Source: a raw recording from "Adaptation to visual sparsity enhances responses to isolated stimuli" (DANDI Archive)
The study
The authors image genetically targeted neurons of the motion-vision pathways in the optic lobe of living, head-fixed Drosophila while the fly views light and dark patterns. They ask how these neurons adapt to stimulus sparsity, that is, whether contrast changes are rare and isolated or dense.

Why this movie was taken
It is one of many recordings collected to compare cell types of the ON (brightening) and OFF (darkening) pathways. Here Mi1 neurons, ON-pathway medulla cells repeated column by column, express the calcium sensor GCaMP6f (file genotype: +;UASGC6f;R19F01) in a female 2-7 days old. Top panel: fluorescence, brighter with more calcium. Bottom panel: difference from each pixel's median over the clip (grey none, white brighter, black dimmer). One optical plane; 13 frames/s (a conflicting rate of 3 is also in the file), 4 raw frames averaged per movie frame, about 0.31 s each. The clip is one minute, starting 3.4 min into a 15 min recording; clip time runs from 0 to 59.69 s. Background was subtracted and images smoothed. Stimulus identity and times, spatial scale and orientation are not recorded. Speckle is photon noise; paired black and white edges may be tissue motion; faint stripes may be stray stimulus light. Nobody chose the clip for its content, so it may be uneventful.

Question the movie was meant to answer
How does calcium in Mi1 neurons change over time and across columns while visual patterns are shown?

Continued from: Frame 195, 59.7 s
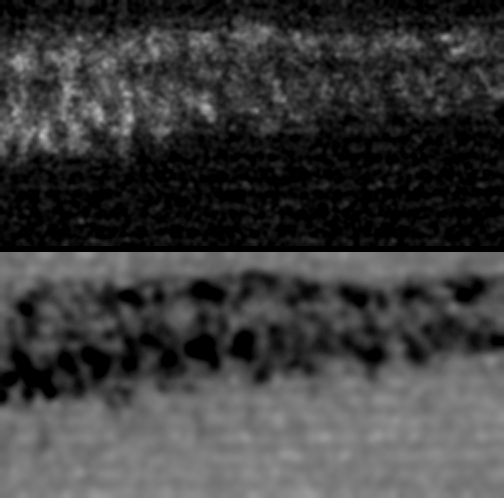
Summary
Mi1 neurons carry ON signals column by column. In other work, light reduces L1's glutamate release, lifting inhibition that needs GluClα and also involves GABA (PMC6845231), and depolarized Mi1 excites T4. Here GCaMP6f shows Mi1 calcium spending most of the minute within about 15% of its median, interrupted by losses shared among all imaged columns. The clip opens about 36% down and recovers by 0.6 s. Losses of about 20-25% follow at 14.8, 20.6-21.8, 45.5 and 55.1 s, and milder ones at 1.5, 32.3, 39.1, 50.8 and 52.3 s. From 26.8 to 30.5 s calcium stays low with two minima, about 35% at 27.4 s and 37% at 29.8 s. The last loss begins after 58.2 s and is the deepest, 47% at 59.7 s, with no recovery recorded. Renewed L1 inhibition during darkening could cause these losses and would probably lower acetylcholine release onto T4. The tissue jumps at 42.5 s without any loss, and fine texture fades only in proportion to brightness in the troughs, so sideways motion and blur are poor explanations; movement in depth is not excluded. No sustained ON peak stands out; the highest frame, 37.8 s, is about 22% above median.

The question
The movie answers partly. Mi1 signal changes as irregular, largely synchronous troughs from a fairly steady level, rather than isolated column-by-column peaks. The frames at 0.0, 27.4 and 59.7 s show widespread loss, while 53.5 s shows signal slightly above median. Columns lose similar fractions, but their timing differs a little: the thin end tends to follow the thick end, by roughly a tenth of a second on average and by several tenths after some troughs (21.8, 28.3, 51.1, 52.6 s). Without stimulus identity or times these changes can't be tied to ON or OFF steps, and the clip can't test adaptation to sparsity.

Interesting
1. Mi1 signal falls further below its median (47%) than it rises above it (22%). Tonic calcium that inhibition briefly removes would do this. Two other Mi1 recordings range more widely, one falling about 85% from a plateau and one rising to about 250% above median, so this is not a fixed property of the cell type. Confidence is moderate for the asymmetry, low for the cause. Stimulus-aligned imaging with a calcium-insensitive red marker would separate calcium from movement in depth.

2. The thin end lags the thick end, and the lag grows along the band. It could reflect a pattern reaching successive columns or slower Mi1 kinetics there. Confidence is fairly good for the lag, low for the cause. The dark spots that recur in each trough simply mark the brightest arbors, whose fractional loss is no larger. Mapping receptive fields and giving full-field flashes would show whether the lag follows the stimulus or the cells.

3. Faint stripes occur at 25.5-27.4 s and from 57.8 s to the end, each time starting about a second before a deep trough; troughs at 0.0 and 29.8 s are as deep without them. If they are stimulus light, a pattern change may inhibit many Mi1 columns, perhaps through their surrounds. Confidence is low with two episodes. Logged stimuli and dark controls would test this; removing GluClα from Mi1 alone may not, because ON responses survive it (PMC6845231).

